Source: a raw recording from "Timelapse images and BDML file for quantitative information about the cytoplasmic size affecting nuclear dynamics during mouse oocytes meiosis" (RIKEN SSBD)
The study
The authors follow live mouse oocytes with normal, experimentally halved or doubled cytoplasm through meiosis I by 3D confocal time-lapse, to test how cytoplasm size affects the acentrosomal spindle and chromosome alignment. Other recordings in the collection show microtubule-organising centres or kinetochores.

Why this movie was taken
It is a control oocyte, for comparison with halved and doubled cytoplasm; any sham handling is not recorded. It is one recording of many and was not chosen for what it shows. Left panel: chromosomes in magenta and spindle microtubules in green, both inferred from appearance because the labels are not recorded. Right panel: transmitted light, same field. The field is 53 µm wide (0.166 µm per pixel), smaller than the cell. There are 162 frames; the interval is not recorded, but companion recordings use 5 min, which would give 0 to 805 min (inferred). The time of nuclear envelope breakdown is not recorded. The fluorescence is a z-projection, so depth is lost; it was lightly smoothed and shrunk, with fixed contrast per channel. Whole-field shifts between frames may be microscope re-centring (inferred), not cell movement.

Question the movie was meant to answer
How do the chromosomes and spindle behave over time during meiosis I in an oocyte with normal cytoplasm?

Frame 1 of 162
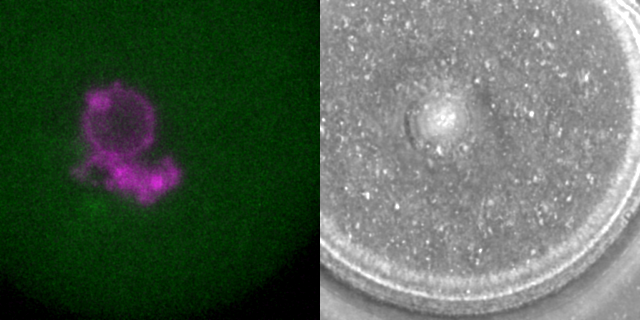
This is a fully grown mouse oocyte resuming meiosis I, with 20 pairs of homologous chromosomes to align and separate. It has no centrioles, so in mouse oocytes generally, microtubules grow from many cytoplasmic organising centres and around the chromatin after nuclear envelope breakdown. Motors and crosslinkers sort them into a ball and then a bipolar spindle, while kinetochores gradually attach each bivalent to opposite poles. The spindle then moves to the cortex, largely through actin, so that division expels a small polar body. The study asks how cytoplasmic volume, which sets the supply of spindle material and dilutes nuclear factors, affects this; this oocyte is the normal-volume reference.

Here the oocyte has no spindle. Chromatin still wraps a round, dark core about 12 µm across, which matches the rounded body in transmitted light and is probably the nucleolus; the rest is a clumped mass beside it, without resolvable bivalents. The microtubule signal is mostly diffuse, suggesting largely unassembled or unresolved label, with one faint focus near the chromatin that may be an organising centre. The oocyte is therefore probably close to nuclear envelope breakdown, but no clear nuclear boundary shows whether the envelope is still intact.

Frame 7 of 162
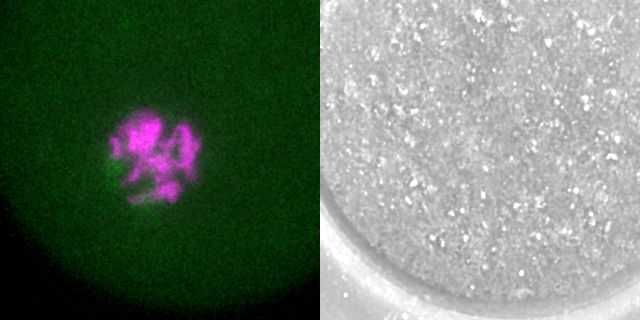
The oocyte has very probably gone through nuclear envelope breakdown, about 15 to 20 min into the movie if frames are 5 min apart. The nucleolus, with its rim of chromatin, persisted to frame 4 and was gone by frame 5. Its loss from both the chromatin projection and transmitted light argues against a simple focus shift. The envelope itself is unlabelled, so this timing is inferred. In mouse oocytes generally, CDK1-cyclin B drives both nucleolar disassembly and envelope breakdown.

The chromatin then gathers into a cluster about 15 µm across and brightens sharply, probably through condensin-driven compaction and crowding, into thick, partly separate pieces that are not yet countable bivalents. The brightest mass lies toward the former nucleolus, perhaps chromatin that collapsed from its surface.

Weak microtubule patches now sit against one side of the cluster, probably around organising centres that can now reach the chromosomes. There is still no microtubule ball or axis, so spindle assembly has barely begun.

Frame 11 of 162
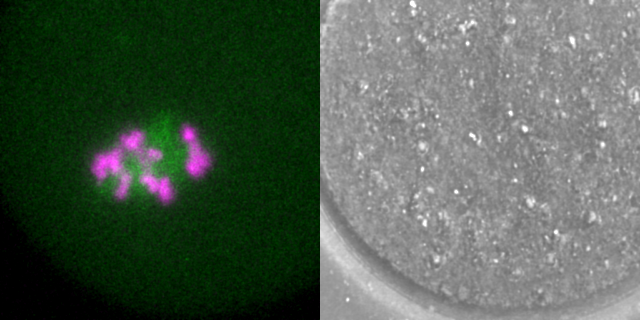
The oocyte is now building its first microtubule mass among the chromosomes, about 30 to 35 min after the inferred envelope breakdown if frames are 5 min apart. The weak patches beside the cluster give way by frame 9 to microtubules in a gap opening within it, and this signal strengthens through frame 11. Growth next to chromatin fits Ran-GTP-driven nucleation, together with organising centres drawn inward, though neither is labelled here.

The chromosomes spread as the microtubules grow: the cluster widens from about 15 to 20 µm, flattens slightly, and one group separates from the rest. Chromatin also condenses into shorter, thicker blocks, still too clumped to count as bivalents. In mouse oocytes generally, the growing microtubule ball and chromosome-arm motors carry chromosomes to its surface. The same is probably starting here, although a projection cannot prove that the microtubules lie inside the cluster.

There are no poles or axis, so this separation is early rearrangement, not segregation of homologues.

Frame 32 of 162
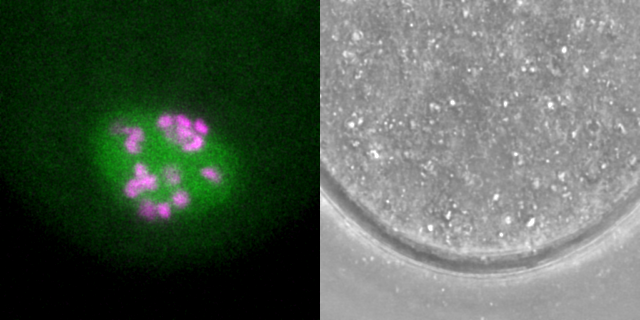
The oocyte has built a microtubule ball and is now stretching it into a short spindle, about 2 h 15 min after the inferred envelope breakdown if frames are 5 min apart. Between frames 15 and 21, the clumps resolve into compact bodies, probably bivalents, around a rounded microtubule mass. Most lie at its rim, supporting the earlier suggestion that they are carried to its surface. Projection overlap still prevents a reliable count of 20.

The ball becomes an ellipse quickly, from about 19 µm long at frame 21 to 24 µm at frame 25, while its width stays near 17 µm; it then holds about 25 µm. By frame 32, microtubules extend beyond the chromosomes at both ends, and most chromosomes occupy a broad middle zone. This resembles the prometaphase belt known in mouse oocytes. Kinesin-5 probably slides antiparallel microtubules apart, but tilting could also alter the outline. The ends remain blunt and the chromosomes unaligned.

The projected gap between the spindle and the nearest cell edge roughly halves, from about 11 to 6 µm between frames 20 and 32, which could reflect early migration or cell rotation.

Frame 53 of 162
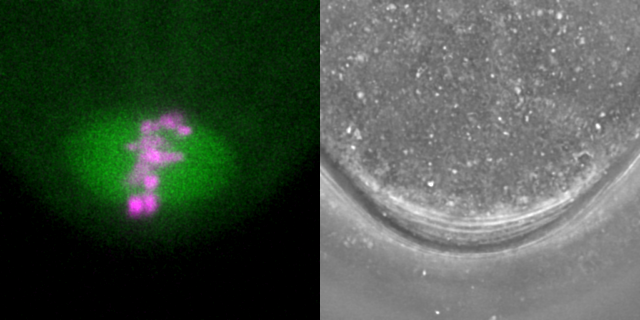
The oocyte has moved most of its chromosomes to the spindle equator, forming a first, still uneven metaphase plate about 4 h after the inferred envelope breakdown if frames are 5 min apart. Alignment comes late and not steadily: through frame 47 the bivalents spread over about 15 to 21 µm of the axis, widening and narrowing, often in a ring-like pattern. By frame 49 they occupy about 13 µm, and by frame 53 about 10 or 11 µm, with a tighter core.

Some chromosomes lie stretched along the spindle axis in frames 46 and 49, and one still projects from the plate. This suggests that opposite poles are starting to pull on paired homologues, although overlapping bivalents could look similar. Chromokinesins and maturing kinetochore attachments probably drive the convergence.

The spindle reaches about 28 µm, with clear microtubule halves flanking the plate. It also keeps nearing the cell edge until about frame 40, when the projected gap is about 4 µm, then stops there. It therefore probably reaches the cortex before its chromosomes align, though cell rotation could contribute. By frame 53 it lies roughly parallel to that cortex, and a more edge-on view may exaggerate the narrowing. Homologues have not separated.

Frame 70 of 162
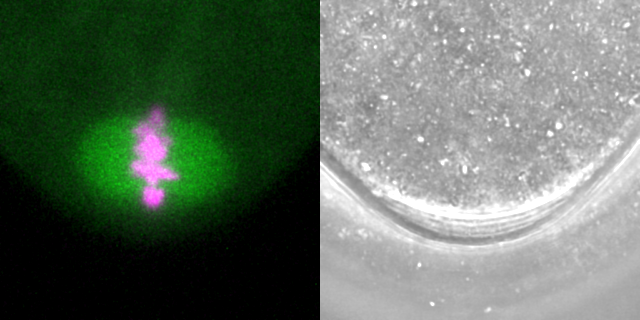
The oocyte now has a more compact metaphase plate, about 5 h 25 min after the inferred envelope breakdown if frames are 5 min apart. Alignment was not steady: within 10 min of frame 53 the plate loosened to about 14 µm along the axis, with one chromosome standing well toward one pole at frame 55. By frame 59 another stood well toward the opposite pole, so the plate at frame 53 was only provisional. The second outlier is no longer separate by frame 61, and a last body on the first side joins the plate by frame 62. By frame 70 the chromosomes occupy about 8 µm along the axis, with a core near 5 µm.

Several bivalents again lie stretched along the axis, strengthening the case for opposing pulls on paired homologues. Excursion and return probably reflect faulty attachments being released and remade, as Aurora kinases do in mouse oocytes, though kinetochores are unlabelled and overlap can hide stragglers.

The spindle stays blunt-ended and parallel to the cortex, about 26 µm long, without clear migration or anaphase.

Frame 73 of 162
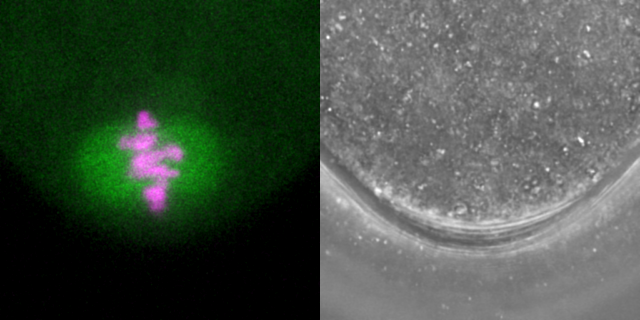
The oocyte is still adjusting its metaphase plate, about 15 min later if frames are 5 min apart. Individual bivalents keep shifting along the spindle axis, so the compact plate at frame 70 was another passing state. The chromosomes' axial spread rises from about 8 to 10 or 11 µm by frame 73. Small bodies stand apart at the edge of the plate away from the cortex in frame 71, and by frame 73 that edge again looks like one body.

The core opens into finger-like pieces lying along the axis, with neighbours offset toward opposite poles. This fits bivalents under opposing pulls but not yet balanced at the equator, probably because the forces on their kinetochores still fluctuate. Slight spindle rotation or changing overlap could also make the plate look looser.

No two chromosome sets separate, so this is not anaphase. The spindle remains about 25 µm long, blunt-ended and parallel to the cortex, without clear migration.

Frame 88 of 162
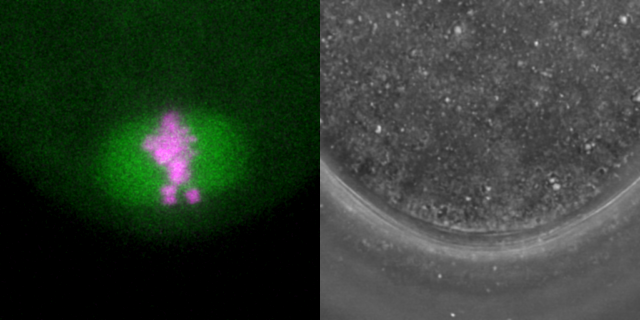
The oocyte stays in a dynamic metaphase-like state, about 6 h 55 min after the inferred envelope breakdown if frames are 5 min apart. Its plate tightens and loosens more than once: from about 9 or 10 µm along the axis at frame 75 to about 7 µm at frames 76 and 77, back to about 9 µm at frames 78 to 80, then about 7 or 8 µm at frames 81 to 84. At frame 85, two bodies stand off one face near the cortical end of the plate. One still does at frame 88, while most chromosomes remain near the equator.

Repeated displacement suggests that a few bivalents lack stable, balanced attachments. Aurora kinases probably keep these open to correction; attachments in mouse meiosis I are known to stay unstable because Aurora B/C is not moved away from them when bivalents stretch (PMC7363986). Late stragglers would not necessarily hold off anaphase, because the checkpoint responds weakly to a few misaligned bivalents (PMC3898714). Projection cannot show whether the displaced bodies are whole bivalents, and spindle rocking, clearest at frame 85, changes their overlap.

The spindle remains about 25 µm long and roughly parallel to the cortex, without anaphase or clear migration.

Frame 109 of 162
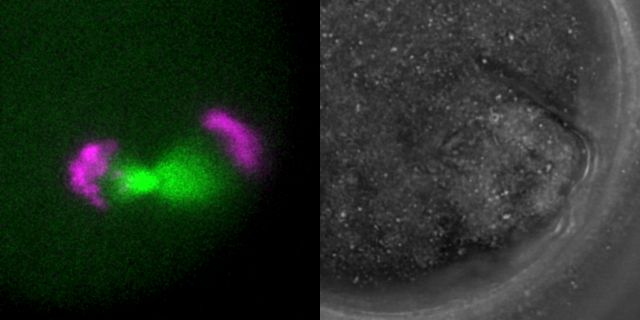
The oocyte has separated its homologues and is now pinching off a polar body, about 8 h 40 min after the inferred envelope breakdown if frames are 5 min apart. The stragglers rejoin the plate by frame 91, and the bivalents loosen again at frames 94 and 95, as the spindle shortens to about 23 µm. At frame 96 the chromosomes spread over about 15 µm, and by frame 97 two sets lie about 16 µm apart, so most of the separation took about 10 min. APC/C-driven cyclin B and securin destruction probably released separase to cut arm cohesin. Segregation is not perfectly even: at frame 97 a short strand trails the set that will be retained, and by frame 109 a small body sits apart from that set, at the end of the microtubule bundle. It may be a lagging chromosome or the near rim of a ring-shaped set.

The microtubules concentrate between the sets, a central spindle that probably helps position the furrow. The cortex already buckles beside it at frame 97. In other mouse oocytes, spindles lying along the cortex also furrow early, because the midzone is close to it (PMC6168559). By frame 109 the bundle narrows to a bright waist, as expected from actomyosin ring constriction, and a cleft outlines a protrusion around the outer set.

The spindle enters anaphase parallel to the cortex in projection, so the outer set is probably turned outward during division; rotation of the whole cell confounds this. Microtubules still span the waist, so abscission is not shown.

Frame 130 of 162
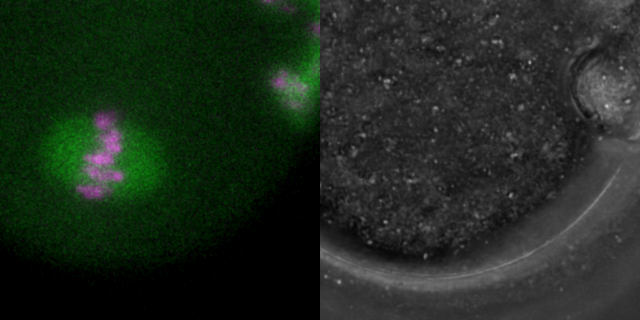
The oocyte has completed meiosis I's visible division and entered meiosis II without an evident interphase, about 10 h 25 min after the inferred envelope breakdown if frames are 5 min apart. The central spindle thins to a thread by frame 113 and is not visible by frame 116, consistent with abscission but not proof of it.

The small body near the retained set stays separate inside the bundle, about 6 µm from the centre of that set at frame 111, while the bundle is cut. By frame 114 it is part of the retained group, so whatever lagged stays in the egg. That set opens into separate condensed bodies, probably dyads, around a small microtubule ball that lengthens by frame 119 to a spindle about 20 µm long. They form a plate by frame 127, far faster than in meiosis I, as in other mouse oocytes, where this congression takes about 70 min (PMC6680117). Renewed cyclin B-CDK1 activity probably keeps them condensed; Emi2 is known to hold mouse eggs at metaphase II. This spindle appears well inside the cell, although projection could hide nearby cortex.

The polar body flattens along the oocyte and becomes two-lobed, with chromatin clusters scattered along microtubules. It may be dividing or fragmenting, without an organised plate; by frame 130 it lies partly out of view.

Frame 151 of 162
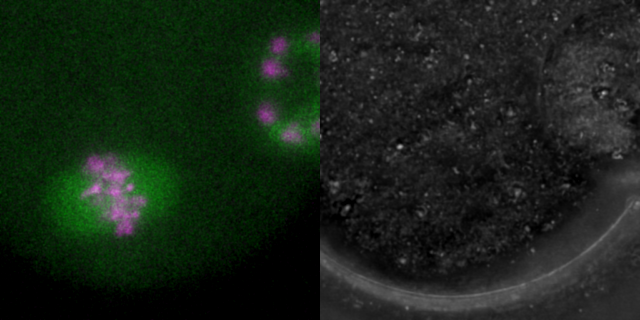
The oocyte is holding a metaphase II-like state, about 12 h 10 min after the inferred envelope breakdown if frames are 5 min apart. Its plate opens and closes repeatedly: the chromosomes span 5 or 6 µm along the spindle axis at frames 131 to 134, 7 or 8 µm at frames 138 and 139, and 5 or 6 µm again at frames 141 to 147. From frame 148 to 151 they spread to about 8 to 10 µm, with several bodies displaced toward either pole. Attachments in mouse eggs are known to be stable from late prometaphase II onward (PMC6680117), so tilting, which could also open the plate, is at least as likely as real loosening, although the spindle stays about 21 or 22 µm long. No two sets separate, so this is not anaphase II, and CDK1 activity and cohesion probably persist. The projected gap between the spindle and the nearest cortex narrows from about 9 to 5 or 6 µm, which could be slow movement outward or rotation of the egg.

The polar body's chromatin remains in about eight clusters around a curved microtubule mass, nearly unchanged from frame 137. That stability weakens the earlier idea that it is dividing; it probably cannot build a working bipolar spindle, although part of it leaves view again.

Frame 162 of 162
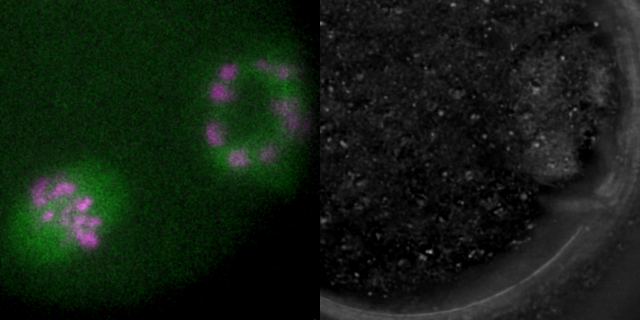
The oocyte ends the movie still holding its metaphase II-like state, about 13 h 5 min after the inferred envelope breakdown if frames are 5 min apart. Its chromosomes narrow to a plate about 4 to 5 µm thick at frame 157, then span 8 to 9 µm at frame 158 and remain open and partly ring-like through frame 162. A change this fast across the whole plate fits spindle rocking better than many attachments failing together, so the spread at frame 151 was probably at least partly tilt. Some bodies do lie stretched along the axis, perhaps as sister kinetochores are pulled oppositely. No two sets separate, so cohesion probably persists, as expected without fertilisation or another activating signal.

The polar body, now nearly all in view, keeps its chromatin in about nine clusters around a microtubule ring with a dark centre, rather than just a curved mass. This supports failure to build a bipolar spindle.

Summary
The oocyte halves its paired chromosomes with a centriole-free spindle, keeping most of its cytoplasm and discarding one set in a polar body. Times assume 5 min frames. Envelope breakdown is inferred at 15 to 20 min from nucleolar loss (frames 4 to 5). Chromatin condensed, and microtubules grew among the chromosomes by 40 to 50 min. Bivalents resolved around a microtubule ball, which lengthened into a blunt spindle between 1 h 40 min and 2 h (frames 21 to 25). The spindle neared the cell edge until about 3 h 15 min (frame 40), before alignment. Chromosomes formed a provisional plate at 4 h 20 min and a tighter one at 5 h 45 min, but individuals kept straying. Homologues separated between 7 h 50 min and 8 h (frames 95 to 97), probably through APC/C-driven separase activation. The cleft narrowed at 9 h, and the central spindle was gone from view by 9 h 35 min. The retained chromosomes formed a meiosis II plate by 10 h 30 min and were still unseparated at 13 h 25 min, resembling metaphase II arrest.

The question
With normal cytoplasm, the spindle went from ball to bipolar before chromosomes aligned (frames 11 to 32). Alignment was slow and reversible: chromosomes converged at frame 53, spread at frames 55 to 59, tightened at frame 70 and kept loosening and tightening until frame 95. The spindle stayed about 25 to 28 µm long, shortening to about 23 µm just before anaphase. Anaphase then separated two sets (frame 97), with a strand trailing the retained set and a small body apart from it at frames 109 to 113, rejoined by frame 114. A polar body formed (frame 109).

The movie answers the question clearly for the sequence, but partly for timing, exact alignment and attachment. The interval is inferred, projection confounds tilt with misalignment, and kinetochores are unlabelled. A second control recording follows the same order, with anaphase a similar number of frames after nucleolar loss, but two cells cannot define variability or any effect of cytoplasm size.

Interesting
1. The polar body keeps about nine condensed chromatin clusters around a microtubule ring (frame 162), while the oocyte builds a bipolar spindle. The second control's polar body also holds scattered chromosomes in a microtubule mass without a lasting plate. Its small cytoplasm may lack enough spindle organisers or motors. The difference is clear; the cause is uncertain. Label organising centres and kinesin-5, and compare polar bodies of different volumes.

2. The spindle enters anaphase roughly parallel to the cortex, and the cortex buckles by frame 97. Spindles not perpendicular to the cortex are known to furrow about 10 min earlier (PMC6168559). At frame 109 the waist lies nearer the retained set, with more microtubules on the polar-body side. Late rotation or off-centre furrowing might enlarge the polar body. Confidence is moderate, because projection and whole-cell rotation interfere. Test with 3D membrane and actin imaging and measured polar-body volumes.

3. Anaphase begins within 10 min of a loosened plate (frame 95), and some chromatin then trails. The second control divides from a tight plate. A few misaligned bivalents may escape the checkpoint (PMC3898714), yet one bivalent can hold it in a half-volume oocyte (PMC3220673), so cytoplasm size may set this tolerance. The loosening could also be tilt or early separation, and the trailing body the rim of a ring-shaped set. Confidence is low. Track kinetochores, Mad2 and a securin reporter together at shorter intervals.

